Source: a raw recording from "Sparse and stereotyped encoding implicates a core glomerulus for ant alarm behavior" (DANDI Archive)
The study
The authors image odour-evoked calcium responses in the antennal lobe, the first smell centre of the brain, of living clonal raider ants (Ooceraea biroi). They ask how alarm pheromones are represented across glomeruli and how alike this is between individuals.

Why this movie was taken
It is one of many recordings giving one odour (alarm pheromone, general odorant or paraffin oil control) per trial; this ant belongs to the unilateral alarm pheromone set. Worker, 98-104 days into adulthood, ObirOrco-QF2, 15xQUAS-GCaMP6s: olfactory sensory neuron axons brighten as calcium rises. Right antennal lobe, up lateral, right anterior (picture may be rotated or mirrored). The alarm pheromone 4-methyl-3-heptanone (12%) is given from 2.3 to 7.3 s. Two-photon, 40 volumes, about 1.2 s apart, 0-47.18 s; 0.385 µm per pixel, each panel about 148 µm wide. Left: fluorescence, dim planes brightened. Right: largest rise over the first two volumes, black 0% or less to white +150%; falls are not shown. Both project 8 of 33 planes (35-140 µm deep), so depth is lost. Sideways shifts were corrected per plane; tissue movement or depth drift can still cause speckle, patches or bright edges on the right.

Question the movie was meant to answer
Does fluorescence in the antennal lobe change around the odour, and if so where, when and for how long?

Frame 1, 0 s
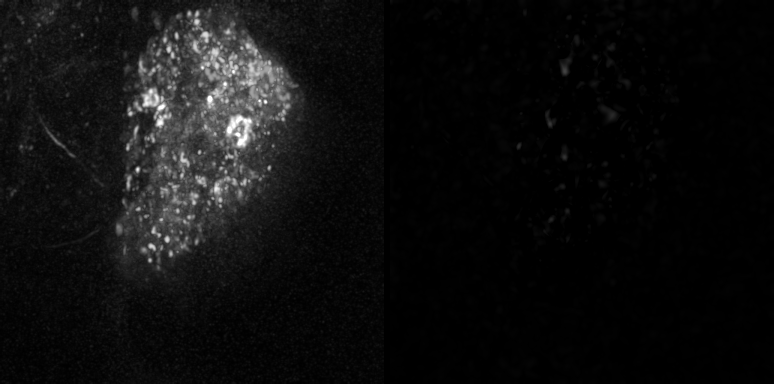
The antennal lobe is at rest before the odour arrives, and its sensory axon terminals carry only baseline calcium. Each olfactory sensory neuron in the antenna expresses a particular odorant receptor together with the co-receptor Orco. An odour that opens this channel complex makes the neuron fire, and the spikes travel along the antennal nerve into the lobe. There they open voltage-gated calcium channels in the terminals, driving transmitter release onto projection neurons and local interneurons. In insects, axons sharing a receptor generally converge on the same glomerulus, so an odour's identity becomes a spatial pattern; clonal raider ants have about 500 glomeruli.

GCaMP6s sits only in the Orco-positive sensory neurons, so this movie reports input to the lobe rather than projection neuron output. The terminals already fill the lobe with a dense, punctate resting glow, strongest in a ring-like cluster that probably outlines one glomerulus. That brightness reflects indicator amount and axon density as well as calcium, so it does not by itself mark activity. The change map holds only faint, scattered specks, as expected from noise or slight motion, with no coherent glomerular response. The test is whether 4-methyl-3-heptanone recruits a few glomeruli or many, and for how long.

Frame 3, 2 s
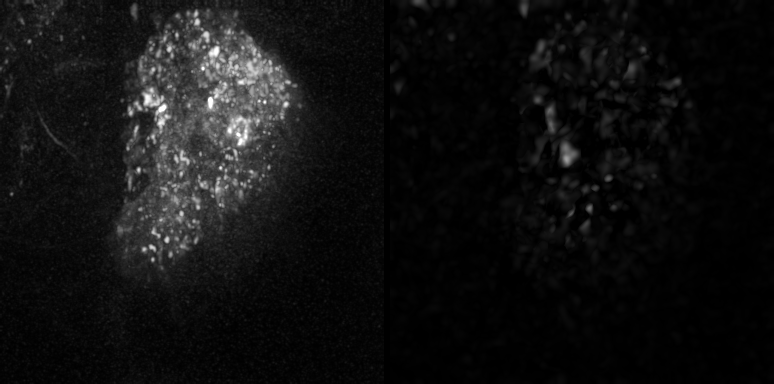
The brain has probably shifted in depth just as the odour arrives, so a sensory response cannot yet be separated from movement. The lobe was quiet through the second volume. In this third one, starting at about 2.4 s, just after odour onset, faint rises are scattered across the whole lobe. At the same time the ring-like cluster loses its open centre, and the thin fibres outside the lobe fade or vanish. Calcium in the terminals would not change those outside structures, but a new depth would. In this group's preparation the ant is glued to its stage and its antennae are restrained (PMC11265976), so muscles inside the head, around the mouthparts or gut, may have pushed the brain, perhaps startled by the pheromone or the airflow, though that is a guess.

The strongest rise is a compact patch about 5 by 8 µm, near the lobe's edge beside the fibre side. Its size could fit part of a glomerulus whose sensory axons are starting to fire, and GCaMP6s would still be rising this early. If it is real input, it should strengthen in the same place while the speckle settles.

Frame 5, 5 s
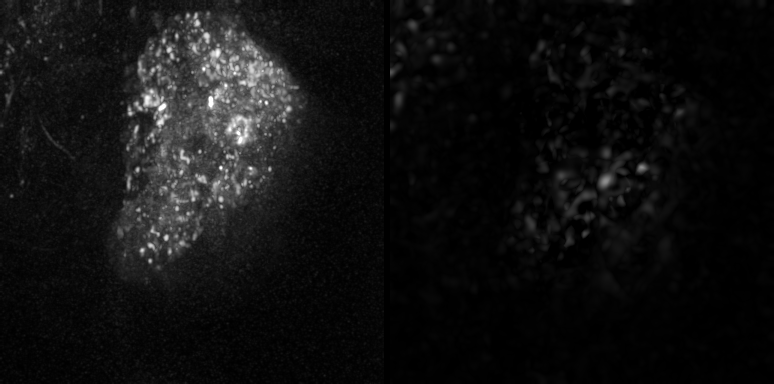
The candidate response near the fibre side has failed its test: the patch had about half its strength by 4 s and is gone by 5 s, with the odour still flowing. Its fade alone would not exclude firing, because GCaMP6s can report a single spike with a decay time of only about 0.7 s (in mouse sensory neurons, PMC5898788). But axons still receiving odour should have kept their calcium high, and the patch rose and fell together with speckle spread through the lobe. Tissue movement is the likelier cause.

The brain is probably a little closer to its resting depth now, since the ring-like cluster has regained its open centre and speckle in the upper lobe has weakened. Yet faint rises among puncta outside the lobe suggest that it has not fully settled. A new focus about 6 µm across, with weaker patches around it, has appeared in the lower-middle lobe about 2.5 s into the odour. Sensory axons entering one or a few glomeruli could be firing there, but this is a single volume. Neither a lasting focal response nor broad recruitment is yet established; persistence at this site would favour real input.

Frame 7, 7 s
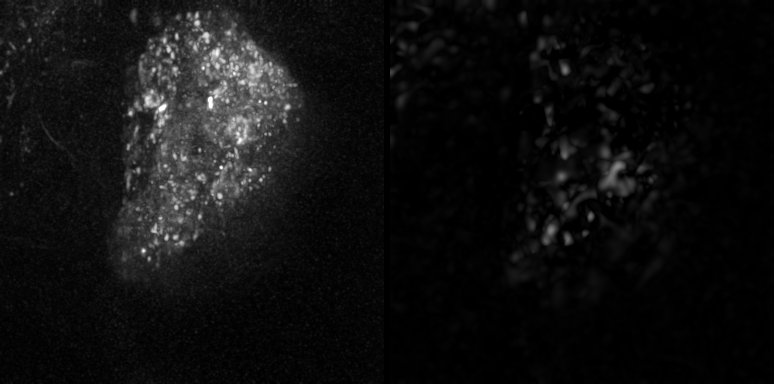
Sensory axons in one glomerulus of the lower-middle lobe may now be firing, but the lobe is still moving and the case is not made. The 6 µm focus seen there at 5 s had largely faded a volume later, so on its own it failed the persistence test. By 7 s, as the odour is about to end, a lobed patch roughly 15 µm across covers that area, a size that could fit a glomerulus filling with calcium. It is brightest about 6-7 µm away from the old focus, and there the rise has built up in steps, from about 20-25% at 5-6 s to nearly 50% now. Such a graded climb fits calcium entry better than a flicker does. A weaker climb has begun toward the lower end, reaching about 30%.

A small spot nearer the fibre side and an arc below the patch stay in place through all three volumes, which flickering noise would not do. Lasting calcium entry could explain them, but so could a sustained depth offset. The latter remains possible for every rise here: the ring-like cluster has blurred again, puncta at the lower end have rearranged, and rises reappear outside the lobe. Input should fade smoothly after odour offset; movement need not follow it.

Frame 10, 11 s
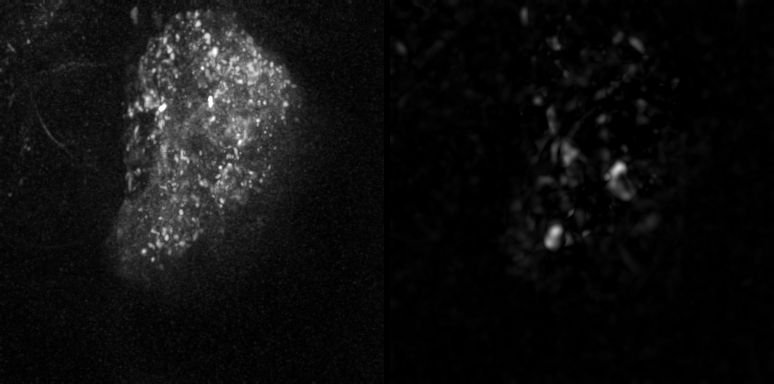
Sensory axons in two small parts of the lobe, probably one glomerulus each, are now most likely responding to the pheromone. The lower-middle patch strengthens by 8 s, and a second, about 7 by 10 µm, brightens toward the lower end, where only a weak spot stood at 7 s. Both hold their place through 10 s, when they look strongest, and dim only slightly by 11 s.

The lobe does shift again: fibres outside it sharpen and the ring-like cluster blurs by 11 s, yet both patches stay, which favours calcium entry over movement. The arc and small spot I called lasting now come and go between volumes, so movement probably explains them.

Peaking after the odour's scheduled end could reflect slow GCaMP6s, odour lingering at the antenna, or continued firing; this movie cannot separate them. Most of the lobe shows no comparable sustained rise, so recruitment looks sparse in these planes. A smooth decline should follow.

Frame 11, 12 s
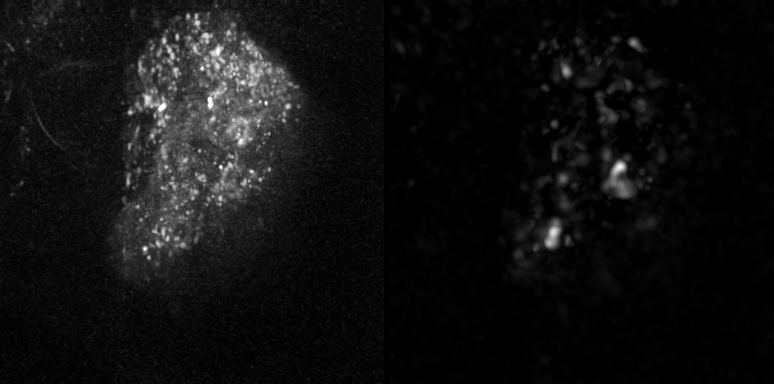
Sensory axons in the two responding sites still hold raised calcium nearly 5 s after the odour's scheduled end, so the decline I expected has not begun. Both patches brighten again, the one at the lower end by about a fifth. The lower-middle patch also has a fuller lower half and is now about 11 by 15 µm. The slight dimming at 11 s was therefore probably fluctuation.

The lobe has shifted again: the ring-like cluster shows its open centre more clearly and the fibres outside have changed a little. The weaker rise near the fibre side, prominent at 11 s, has largely gone, and new faint ones are scattered through the upper lobe, as movement would produce. Two patches outlasting these changes strengthens the case for calcium entry, probably in one glomerulus each.

GCaMP6s decay alone would probably have dimmed them by now, so lingering odour or continued firing is more likely, though a lasting depth offset could contribute. A late peak is usual in this kind of recording: the same group, also giving a 5 s odour, takes its peak from volumes 9-14 at about 0.8 s each (PMC11265976).

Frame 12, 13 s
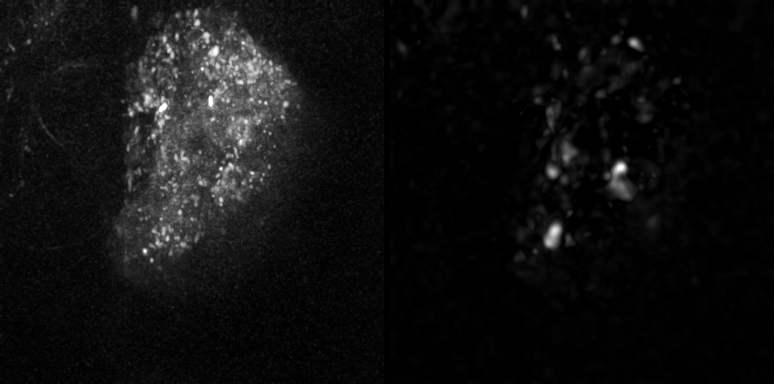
Sensory axons at both responding sites still hold raised calcium about 6 s after the odour's scheduled end, with no general decline. The patch at the lower end keeps its place and is slightly brighter, and so is the compact upper part of the lower-middle patch, about 5-6 µm across. The broader lower part of that patch narrows by about 1 µm but keeps nearly all its brightness.

The patch is therefore holding steady as a whole, although its upper part is much the brighter. The two parts could be separate axon groups, perhaps in neighbouring glomeruli, or unequal parts of one glomerulus; my "one glomerulus each" is therefore less secure for this patch. A small change in depth could explain the narrowing, because the ring-like cluster blurs again and upper-lobe puncta rearrange.

A small spot and a triangular patch appear near the fibre side, where rises have come and gone before, so movement probably explains them. Persistence at two sites still favours a sparse, lasting input.

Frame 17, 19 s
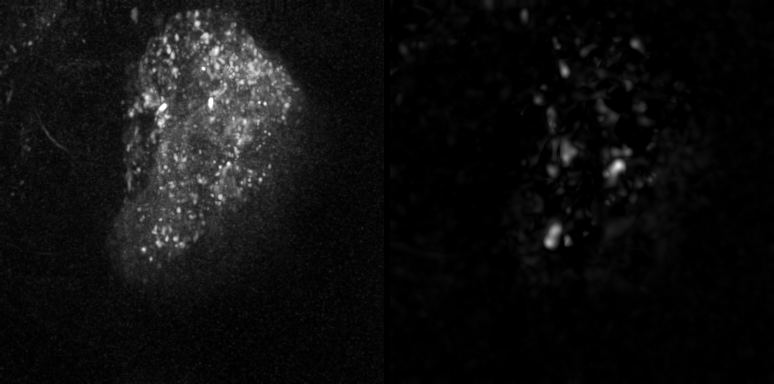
Sensory axons at both sites probably still hold raised calcium nearly 12 s after the odour's scheduled end, though their response may be starting to wane. The patch at the lower end dims at 15 s, recovers by the next volume and stays in place, but by 19 s it has lost about a quarter of its strength at 13 s. The compact upper part of the lower-middle patch remains bright through 18 s and is somewhat weaker at 19 s. Its broader lower part lasts just as long, then almost disappears in one volume.

Because the upper part only weakens while the ring-like cluster and outside structures change in that same volume, a small depth shift may explain much of this loss. A faster fall of calcium in those particular axons is also possible. A short row of spots above the patch, clear at 18 s and weaker at 19 s, is too brief to call recruitment.

The triangular patch near the fibre side, which I attributed to movement, keeps returning to the same place and persists from 16 s. A weak response there is possible, but a lasting depth offset could look the same.

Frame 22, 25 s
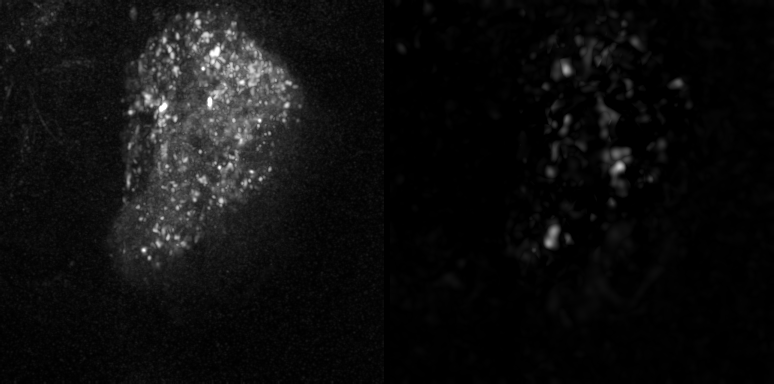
Sensory axons at the two responding sites probably still hold raised calcium about 18 s after the odour's scheduled end, but both responses are now waning. The patch at the lower end and the compact core of the lower-middle patch keep their places, each losing about a fifth of its rise since 19 s. Both now stand at roughly 60-70% of their strength at 13 s.

Around that core, a broad lobed rise about 13 by 17 µm flares at 23 s and is mostly gone by the next volume. The glow fills an area the size of a glomerulus while puncta elsewhere in the lobe and the curved fibre outside hardly change, so no lobe-wide shift accounts for it. A brief burst of firing is possible, as GCaMP6s could follow so short an event. Local displacement is also possible, because part of the flare lies where the short-lived 5 s focus stood.

The row of spots above the core, which I called too brief, persists throughout; it may be weakly recruited axons or a lasting depth offset. The triangular patch near the fibre side fades between 22 and 25 s as an upper-lobe spot strengthens. Such a late, opposite change probably reflects slow drift, leaving the two original sites the best-supported input.

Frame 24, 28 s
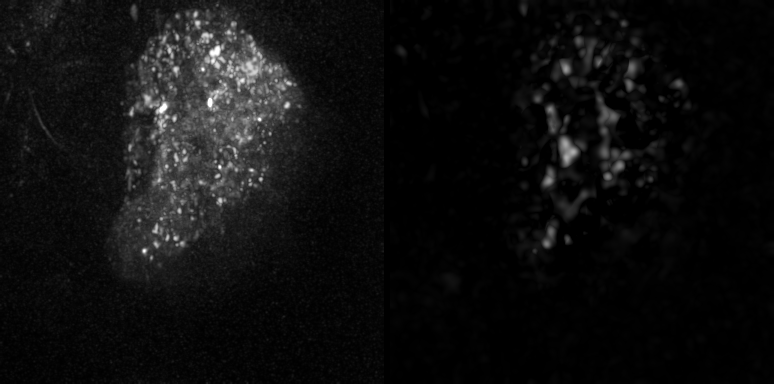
The brain has probably shifted in depth again, so the joint dimming of the two responding sites cannot yet be read as the end of sensory input. Both hold at 27 s, about 20 s after the odour's scheduled end. By 28 s the core of the lower-middle patch has lost about a quarter of its rise and the patch at the lower end nearly half, though both are still present.

In that same volume a triangular rise, about 7 by 11 µm, reappears near the fibre side, with others along that margin, and the lobe's puncta rearrange more than in any earlier volume. The curved fibre outside the lobe, already sharper at 27 s, stays sharp. Newly firing axons this late are possible, but simultaneous gains and losses fit tissue displacement better.

Calcium could fall this far in one volume, so the speed of the dimming does not settle its cause; its timing with the shift does more. If the sites recover when the lobe settles, input probably continues; if not, the response may be waning, or part of their signal may have depended on depth.

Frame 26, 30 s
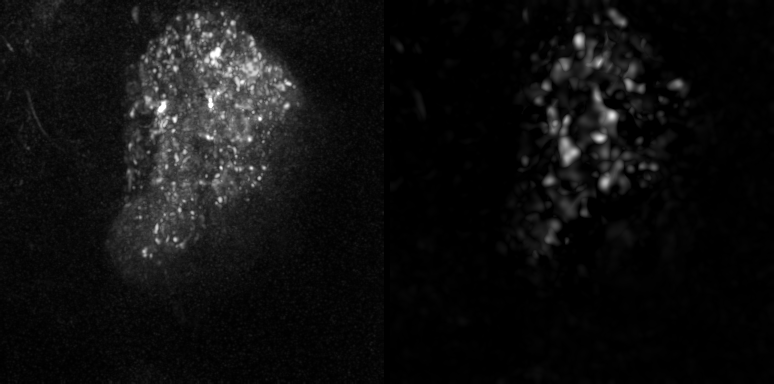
The brain is probably still moving in depth, so the speckled rises now spread through the lobe are poor evidence that more sensory axons have been recruited, about 23 s after the odour's scheduled end. From 28 to 30 s they multiply from the upper lobe to the lower end while puncta rearrange, the curved fibre outside shifts, and a faint rise along it strengthens. Calcium in glomerular terminals would not explain changes in that fibre.

Recovery at the two original sites is not convincing. The lower-end patch stays at its reduced level of 28 s, now surrounded by a diffuse group of rises, so its response may be ending or its axons leaving the sampled planes. In the lower-middle lobe a focus about 5 µm across brightens at 30 s, where brief foci stood at 5 and 23 s, but so do two spots further up the lobe and the triangular patch near the fibre side. Renewed firing is possible; displacement explains the joint change better. Only rises that stay in place after the lobe settles would support continuing input.

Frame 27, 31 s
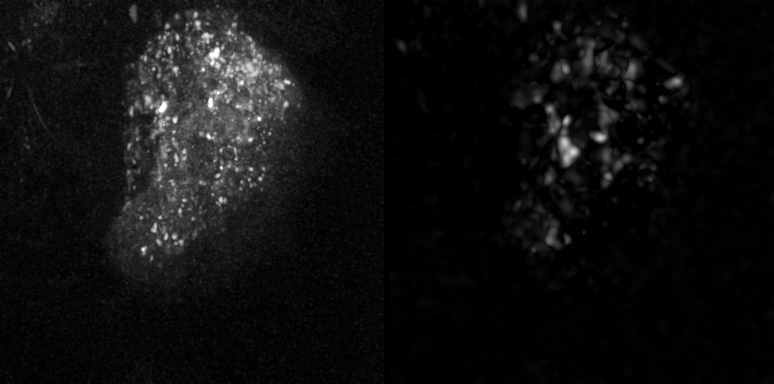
The lobe is probably still displaced about 24 s after the odour's scheduled end, and the rises that multiplied at 30 s are not lasting as sustained sensory firing would. Speckle thins across the middle of the lobe. The lower-middle focus that had just brightened loses more than half its rise, and the brighter of the two spots further up loses over a third. Such brief rises could in principle be short bursts, but they come and go with movement: the curved fibre outside the lobe shortens and fades while rises appear among other structures beyond the upper lobe.

The triangular patch near the fibre side behaves differently: it keeps its place and shape, and is now the strongest rise. Late or weak input there remains possible, but its earlier fading and return during shifts makes a depth offset likelier. At the lower end, a small compact focus brightens again within the diffuse group, a partial recovery that is only one volume old.

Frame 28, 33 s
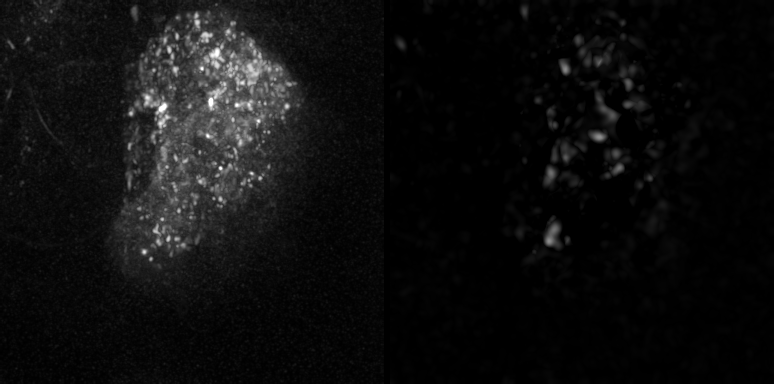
The sensory axons at the lower-end site probably still hold some raised calcium about 25 s after the odour's scheduled end, because this site recovers as most other rises fade. The brain has now moved back toward its starting depth: puncta across the lobe again resemble their pattern at 27 s, speckle thins and the curved fibre outside sharpens. With the tissue nearly back in place, the lower-end focus is a compact patch roughly 6 by 9 µm, among the strongest in the lobe, and its rise of about 45% is close to the 50% it had at 27 s. Much of the intervening dimming was therefore probably depth, and lingering odour or continued firing remains possible.

The triangular patch near the fibre side loses most of its rise in the same volume. Losing signal as the brain returns is what a depth offset predicts, so late input there is unlikely.

The lower-middle site has only partly recovered: its core stands at about 30%, against 54% at 27 s, with small spots around it, while the oval spot above persists, slightly dimmer. Input there is probably waning faster than at the lower end.

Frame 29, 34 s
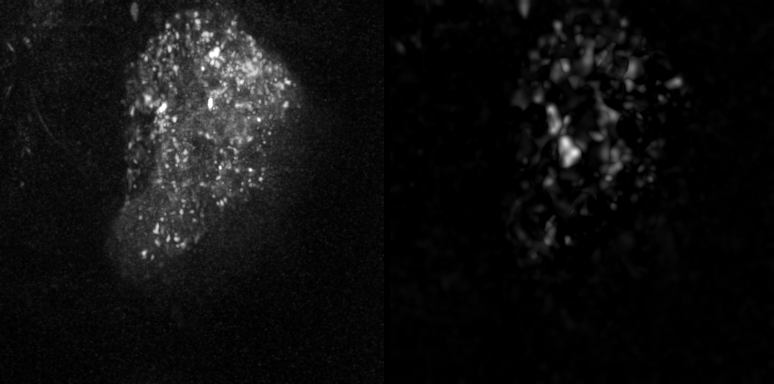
The brain has probably shifted in depth once more about 27 s after the odour's scheduled end, so the sudden loss at the lower end does not show that sensory input has stopped there. The compact patch that recovered by 33 s dims by half and shrinks to thin fragments in one volume. At 33 s it was seen with the lobe nearly back at its starting depth; now the lobe's puncta depart from their resting pattern as far as they did at 30-31 s, when this patch was also weak. Its axons have probably slipped partly out of the sampled planes, though some real decline cannot be excluded.

In the same volume, the triangular patch near the fibre side returns strongly, about 7-8 by 11-12 µm, with an elongated rise just above it. Faint rises multiply across the upper lobe, a structure beyond the lobe brightens, and the curved fibre outside changes. Sensory axons could be firing anew at the triangular site, but it strengthens whenever the lobe leaves its resting depth and weakens when it returns, which favours displacement. The lower-middle site still shows no clear recovery, consistent with waning input there.

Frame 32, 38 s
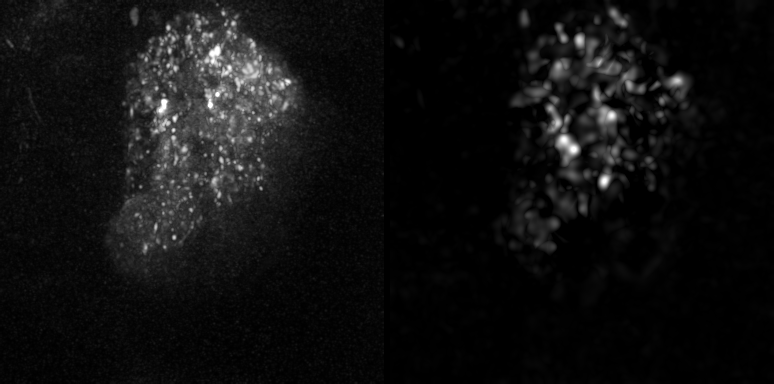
The brain probably shifts again at 38 s, about 30 s after the odour's scheduled end, so the rises now filling much of the lobe are unlikely to mean that many more glomeruli are receiving input. Through 35 s the lobe is nearly steady. By 36 s the lower end's last compact fragments give way to a diffuse glow, and by 38 s its puncta have rearranged within a clearer rounded outline, while the curved fibre outside shortens and shifts. Neighbouring sensory axons moving through the sampled planes would produce such mixed changes.

The triangular patch near the fibre side holds for all four volumes, dims slightly at 36 s, then brightens into two foci. Its persistence keeps late input possible, but its gain coincides with the lobe-wide change. In the lower-middle lobe, weak spots seen by 36 s become a bright focus about 5 by 6 µm at 38 s. Renewed firing there would need to outlast this shift, as the 30 s focus did not.

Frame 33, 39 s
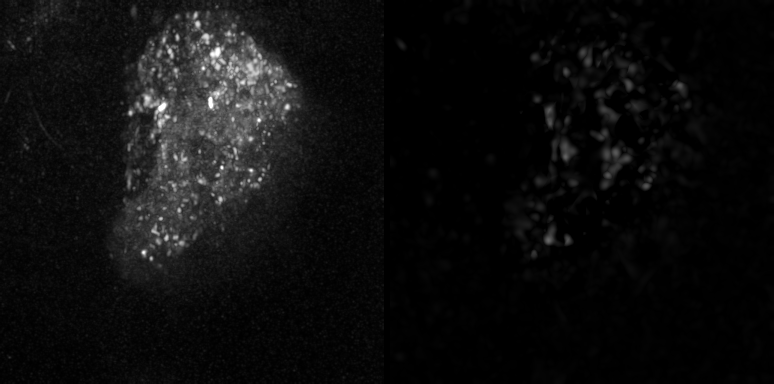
The brain has probably moved back toward its starting depth about 31 s after the odour's scheduled end, and the widespread rises of 38 s collapse throughout the lobe within one volume. Calcium in many separate axon groups would be unlikely to fall in step with the tissue, so the collapse supports sensory axons having moved through the sampled planes rather than a late wave of firing. The tissue changes at the same time: the rounded outline at the lower end softens, a dark gap opens among the puncta along the fibre-side margin, the curved fibre outside lengthens, and the lobe's puncta look more like their resting pattern.

The bright lower-middle focus fails the persistence test, leaving only a weak chain of spots nearby. The triangular patch near the fibre side keeps its place but loses most of its rise, further weakening the case for late input there. At the lower end, two small, modest foci stand out from the former diffuse glow as the tissue returns. Residual calcium of about 25% is possible at the original site, but after this shift it is not evidence of a renewed response.

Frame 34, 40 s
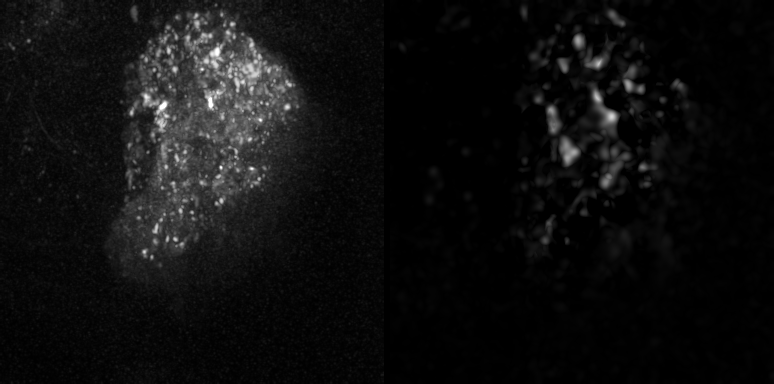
The brain has probably moved again about 33 s after the odour's scheduled end, so the strong rise returning to the middle of the lobe is weak evidence that more sensory axons are firing. Where only a faint streak stood at 39 s, two foci joined by a dimmer area, roughly 11 by 20 µm overall, brighten in one volume. GCaMP6s can rise that fast, so speed alone does not exclude firing. But this is not a new site: the same area brightened at 30 s and at 38 s, each time as the lobe left its resting depth. The triangular patch near the fibre side, the elongated rise above it and several upper-lobe spots gain together with it again. Meanwhile the curved fibre outside fades a little, a structure beyond the upper lobe appears and puncta rearrange, all better explained by displacement.

The lower-middle chain of spots keeps its place, and its lowest focus, where the 30 and 38 s foci stood, more than doubles its rise, so displacement probably contributes there too. The two lower-end foci dim, so they give no support for renewed input. Only persistence once the lobe returns to its resting depth would favour a late response in the middle of the lobe.

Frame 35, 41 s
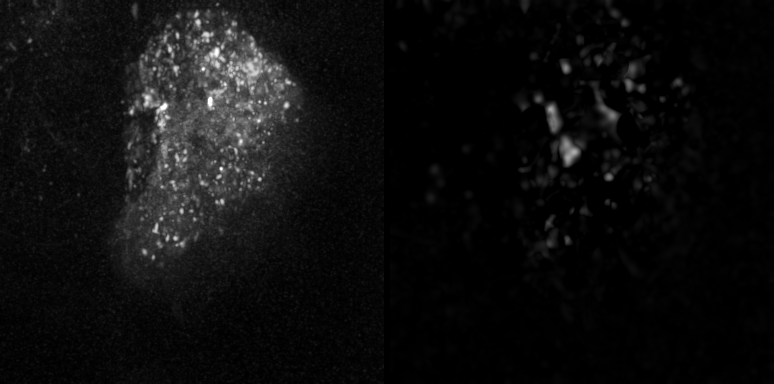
The strong mid-lobe rise fails its first persistence test about 34 s after the odour's scheduled end, so it was probably displaced tissue rather than a late burst of sensory firing. Its two foci lose over a third of their brightness as the lobe's puncta move back toward their resting pattern, leaving a thin branched streak along the edge of a rounded area with no rise. Such an edge would fit a boundary between neighbouring axon groups shifting slightly. Calcium could fall this fast, so it is the link with tissue position, seen here for the third time, that argues for displacement. Several upper-lobe spots fade too, while puncta at the lower end rearrange and the curved fibre outside almost disappears, so the brain is still moving.

The triangular patch near the fibre side and the elongated rise above it keep their place and strength. Weak late input remains possible there, but their history favours a depth offset. The lower-middle chain shrinks to one clear spot about 3 µm across, so any residual calcium there is small. Lower-end foci remain modest.

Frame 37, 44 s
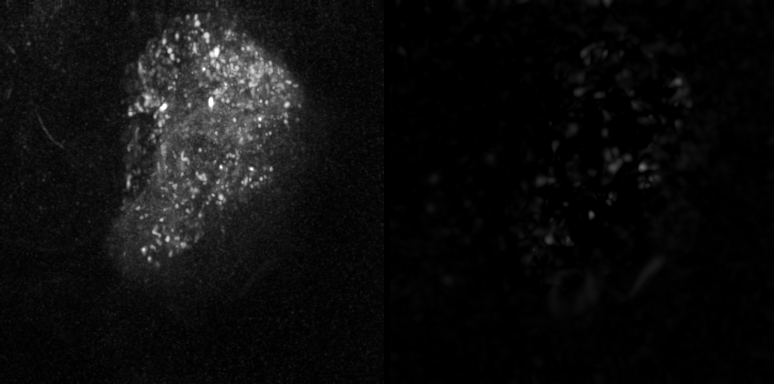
The sensory axons show no convincing lasting response about 36 s after the odour's scheduled end, and most late rises disappear as the brain returns closer to its starting depth than it has been since about 18 s. The triangular patch near the fibre side and the elongated rise above it lose most of their brightness by 42 s and are nearly gone by 44 s, while the branched mid-lobe streak vanishes. Rises that vanish when the tissue comes back into place were most likely produced by its displacement, which weakens late input at those sites further.

Structures outside the terminals change at the same time: the curved fibre returns at 42 s and sharpens by 44 s, when a faint ring and a rod-like structure also brighten beyond the lower end, so the return is not complete.

The lower-end site keeps a small focus at 42 s, about 20%, which stands out from the now quiet lobe; by 44 s it is little above the background. Weak spots persist in the lower-middle lobe, near 10-15%, regrouping into a cluster beside a second small group of puncta. Slight residual calcium is possible at either original site, but both responses are now close to their end.

